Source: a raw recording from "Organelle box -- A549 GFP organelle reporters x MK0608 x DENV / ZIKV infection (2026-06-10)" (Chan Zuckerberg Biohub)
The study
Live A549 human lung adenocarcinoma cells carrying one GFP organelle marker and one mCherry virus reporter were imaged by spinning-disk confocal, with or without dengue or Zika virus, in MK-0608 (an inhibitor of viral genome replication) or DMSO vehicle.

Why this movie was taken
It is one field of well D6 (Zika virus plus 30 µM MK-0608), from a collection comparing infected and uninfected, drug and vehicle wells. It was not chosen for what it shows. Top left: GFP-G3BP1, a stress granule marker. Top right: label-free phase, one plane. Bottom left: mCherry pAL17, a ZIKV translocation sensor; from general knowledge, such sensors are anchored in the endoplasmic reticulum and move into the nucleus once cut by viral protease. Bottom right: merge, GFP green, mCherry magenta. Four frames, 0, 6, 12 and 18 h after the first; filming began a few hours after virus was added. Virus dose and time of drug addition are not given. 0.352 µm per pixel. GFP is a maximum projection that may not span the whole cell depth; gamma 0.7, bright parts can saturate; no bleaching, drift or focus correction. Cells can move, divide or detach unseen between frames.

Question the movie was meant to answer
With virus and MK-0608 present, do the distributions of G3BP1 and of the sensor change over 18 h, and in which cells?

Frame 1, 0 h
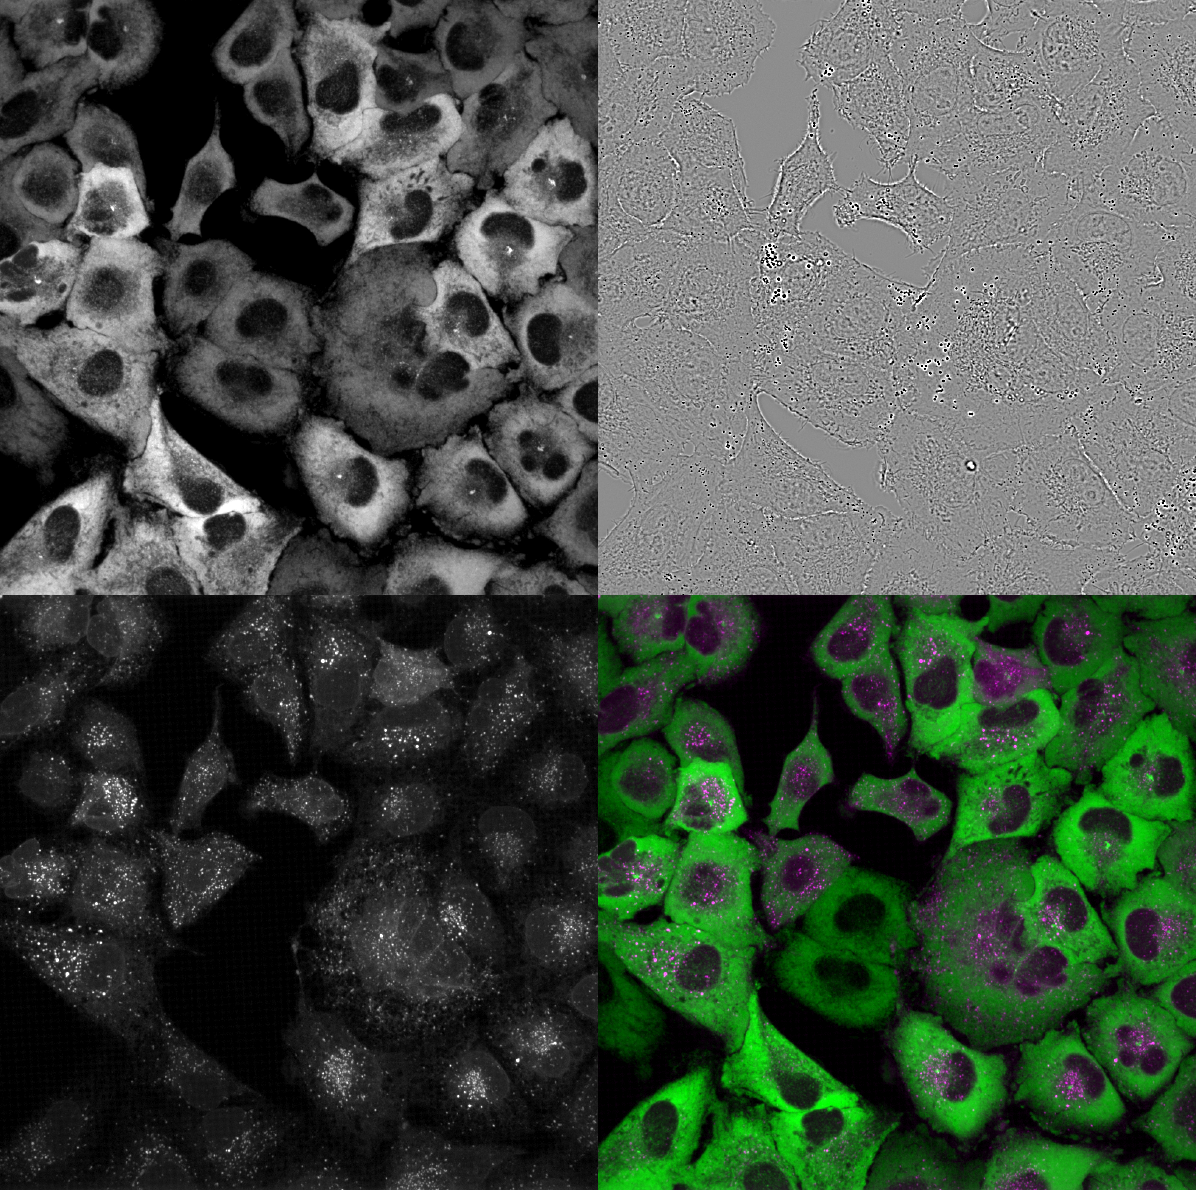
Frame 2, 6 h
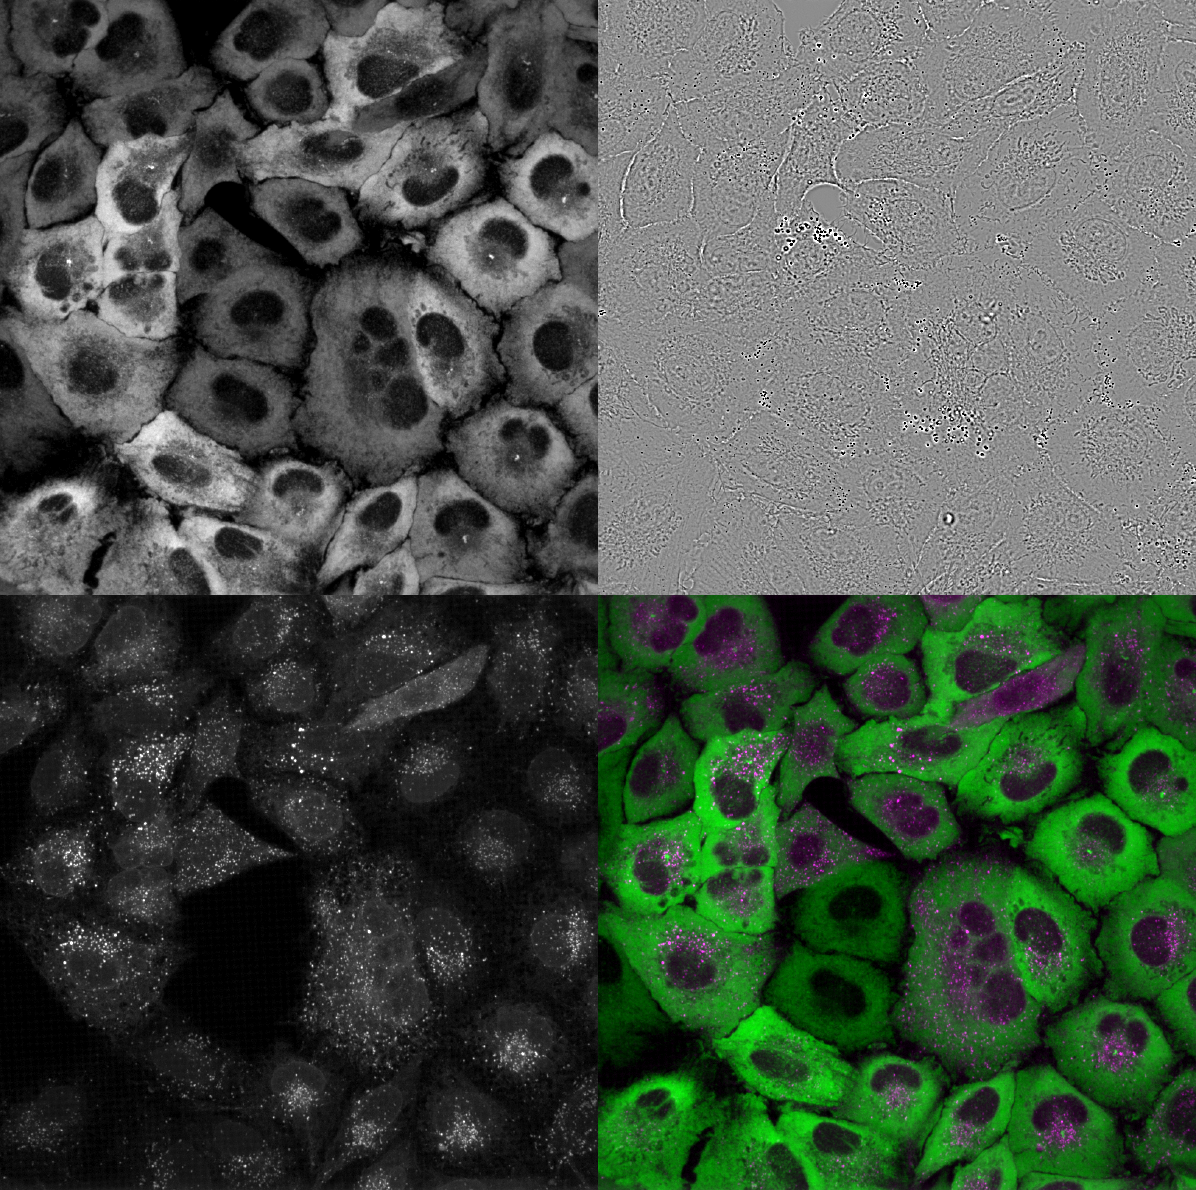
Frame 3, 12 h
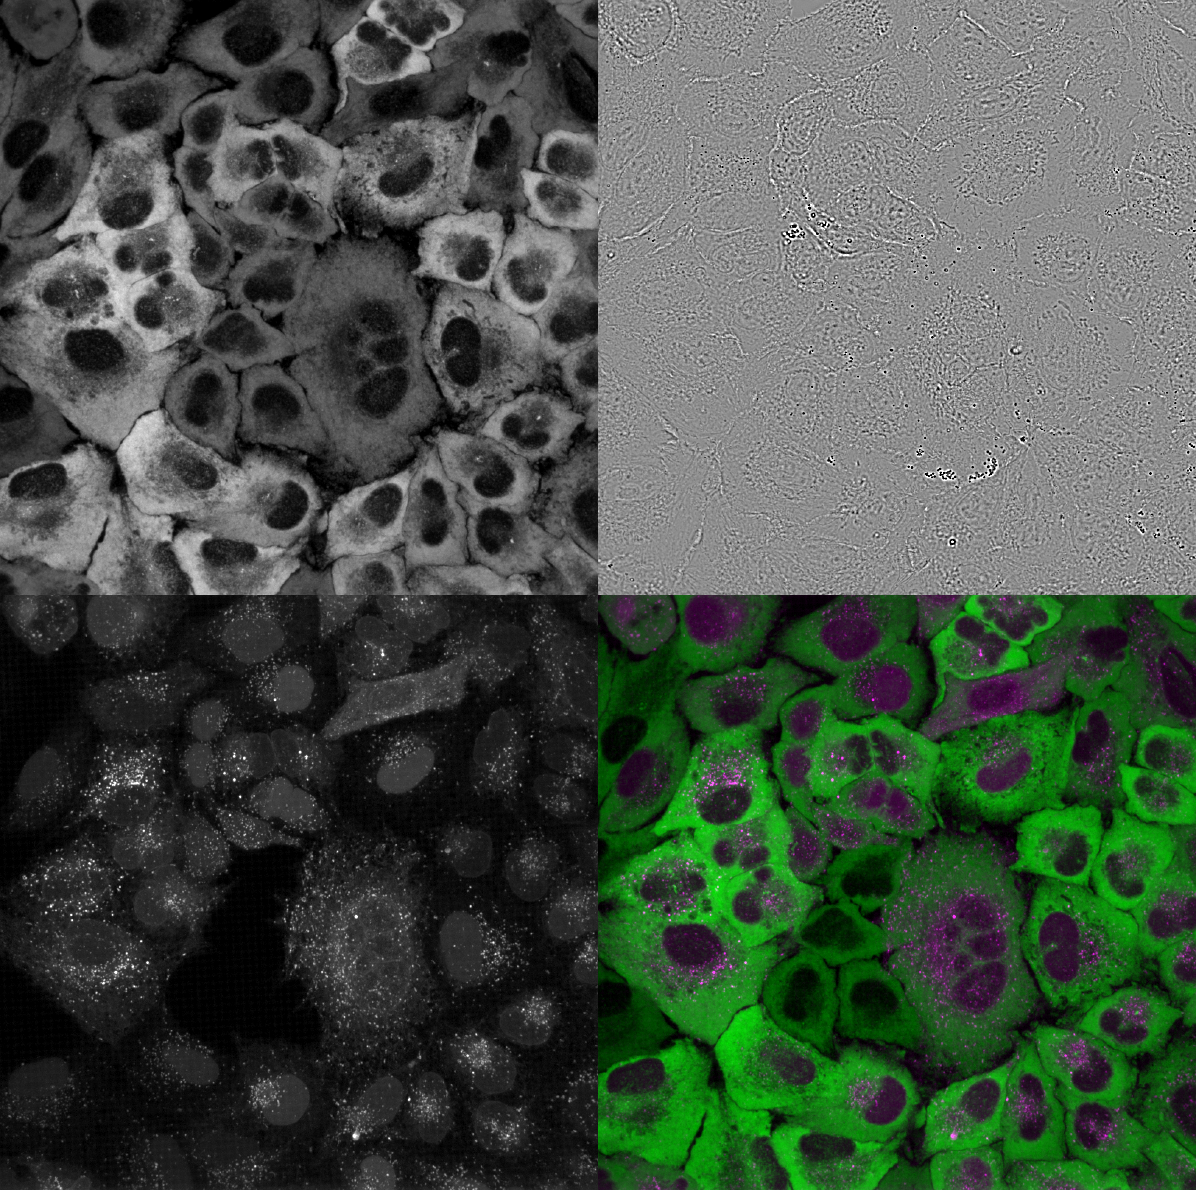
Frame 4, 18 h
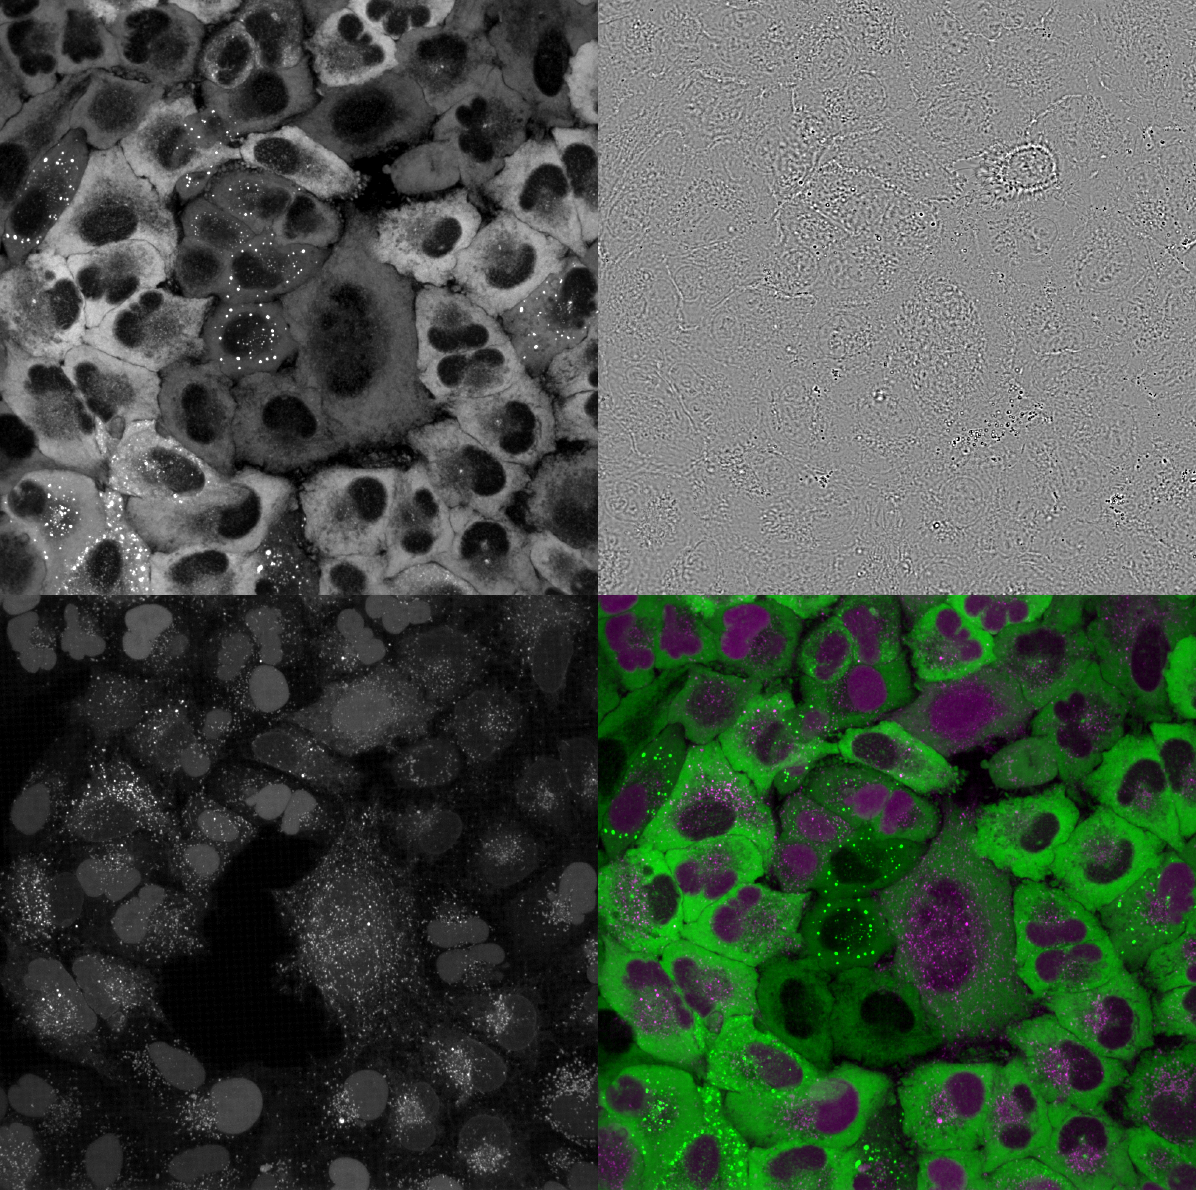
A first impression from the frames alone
Separate nuclei or lobes of the giant cell give way to one large, mottled oval nuclear zone. At 6 and 12 h the giant cell holds several separate G3BP1-excluding bodies. At 18 h they are replaced by one oval zone with a softer edge, partial G3BP1 exclusion and darker spots inside, while the cell stays spread. The notes do not mention this. The nuclei may have clustered and overlapped in projection, a multinucleate cell may have passed through mitosis and rebuilt one nucleus, or the envelope may be breaking down in mitotic entry or injury. Loss of the envelope would also confuse the sensor reading: this cell's sensor is still mainly fine dispersed puncta rather than a clearly filled nucleus. An infection link is a guess.

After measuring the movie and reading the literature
Giant cell's separate nuclei stop looking separate
In one giant lung cancer cell, the bright seams between several nuclear bodies disappear between 12 and 18 hours, leaving one oval area of about the same size, and these images cannot tell whether the bodies packed together or opened out, or were replaced by one large nucleus.

The deciding tests, single GFP planes and a DNA or lamin label, cannot be run on this material. What follows concerns one cell and one 6 h interval.

G3BP1 is cytoplasmic, so nuclei appear as dark holes in GFP. One giant cell has several holes at 6 and 12 h, separated by bright cytoplasmic seams; at 18 h they look like one mottled oval. The loss is real. The strongest seam measured 0.75 and 0.86 of cytoplasm, against a maximum of 0.25 on the equivalent line at 18 h. Contrast inside a central ellipse fell from 0.98 and 0.71 to 0.33. Two uninfected binucleate cells stayed at 0.58-1.32 in 8 of 8 frames, while the cleaner single-nucleus references gave 0.31-0.44. By eye, seams also vanish from sensor and phase.

Two parts of the description fail. The oval is not a new footprint: 1140 um2 at 12 h, 1043 um2 at 18 h. Nor does it admit more G3BP1: median 0.29 falls to 0.21 of cytoplasm. That low level argues against an open envelope, since four round, apparently mitotic cells had centre levels 0.6-0.82 of their surroundings. The edge is only slightly softer.

Two readings remain nearly balanced. Nuclei or connected lobes may have packed together or opened out, hiding or closing their seams (about 50%). The unchanged footprint and spread shape favour this. Or one large nucleus formed unseen by mitosis without division or by fusion (about 40%). The controls favour this: in 3 of 3 multinucleate cells in uninfected wells the gap remained visible throughout, although its clarity varied. I first read agreement between GFP and sensor as evidence for separate bodies; single nuclei can show the same agreement, so that is withdrawn.

Could the display have produced it? A maximum projection that misses part of the cell's depth could remove seams if the bright planes were not sampled, and a single phase plane could miss them too. Neighbouring nuclei are sharp at 18 h, so field-wide defocus is unlikely, but a depth change within this thick cell is untested. Gamma was removed before the intensity measurements, and saturation does not affect this dim cell.

A Zika or drug cause is untested: complete seam loss was found in 0 of 5 other movies, and one cell cannot show association. The record has no paper and does not mention the event. Nuclear fusion and endomitosis in giant cancer cells are in print (PMC9957731), as are polynucleated A549 giants (PMC6199859); only the setting would be new. The archive's 3D stack and virtual nucleus channel are the next check. For sensor scoring, this cell's 18 h nuclear outline in the sensor channel is too indistinct for a reliable reading.

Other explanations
1. One large nucleus formed in the unseen 6 h, by mitosis without division or by nuclear fusion: about 40%. For: seams lost in three channels; interior contrast 0.33, below 8 of 8 binucleate control frames and near single nuclei; it resembles the mottled large single nucleus in field_D_6_11. Against: almost the same footprint before and after; no mitotic figure, rounding or fusion seen; no DNA label.
2. Envelope open at 18 h (mitotic entry or injury): about 5%. Against: GFP stays near 0.2 of cytoplasm across the oval, while four round cells, judged mitotic by eye, give centre/ring 0.6-0.82; cell still spread.
3. A different cell moved over it: about 3%. Against: same place, dim GFP, dispersed sensor puncta and neighbours.
4. Zika or drug as contributor (not exclusive): untested, n = 1 cell. That no uninfected control repeated it (0 of 3 cells) does not establish a link.

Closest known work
Nearest opened: PMC9957731 (passages). Time-lapse of polyploid giant cancer cells with membrane and H2B labels reports nuclear fusion, endomitosis and nuclear fragmentation. Same: separate nuclei becoming one giant nucleus is a recorded event. Differs: serous carcinoma organoids, DNA labelled, no virus. Left as new: only the setting (A549, Zika plus MK-0608 well), and only if the event is real.
PMC6199859 (opened, passages): staurosporine gives flat, polynucleated A549 giants. Same cell line; differs: drug-induced, and no nuclear merging in the passages read.
PMC5180086 (search abstract only): Zika and mitosis abnormalities in neural progenitors; different cells.
PMC9640912 (search abstract only): live dengue protease-dependent ER reporter; related sensor approach only.

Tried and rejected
GFP-sensor agreement as proof of separate bodies: the 18 h oval gives rho 0.43 or 0.54, above shifted controls, but single nuclei give 0.17-0.75 and 2 of 5 exceed their own shifted range. It cannot separate one nucleus from several, so that argument is withdrawn.
The single-nucleus ellipses in a check were misplaced; redone in a check, where some are still imperfect.
Template matching of 12 h to 18 h gave about 0.81, but mirrored and 180-degree versions scored equally, so it reflects the outline only.
Automatic zone segmentation in a check leaked into background; its zone areas and correlations, and the neighbour ratios at badly placed points, were discarded.
Edge width barely separates sharp from soft nuclei (2.1-3.3 um). Field-wide high-frequency content is confounded by new bright granules at 18 h, so it is not a focus test.
Sensor background over the nuclear region relative to cytoplasm was 2.9, 2.1 and 2.3 at 6, 12 and 18 h: no clear translocation, confounded by perinuclear overlap.

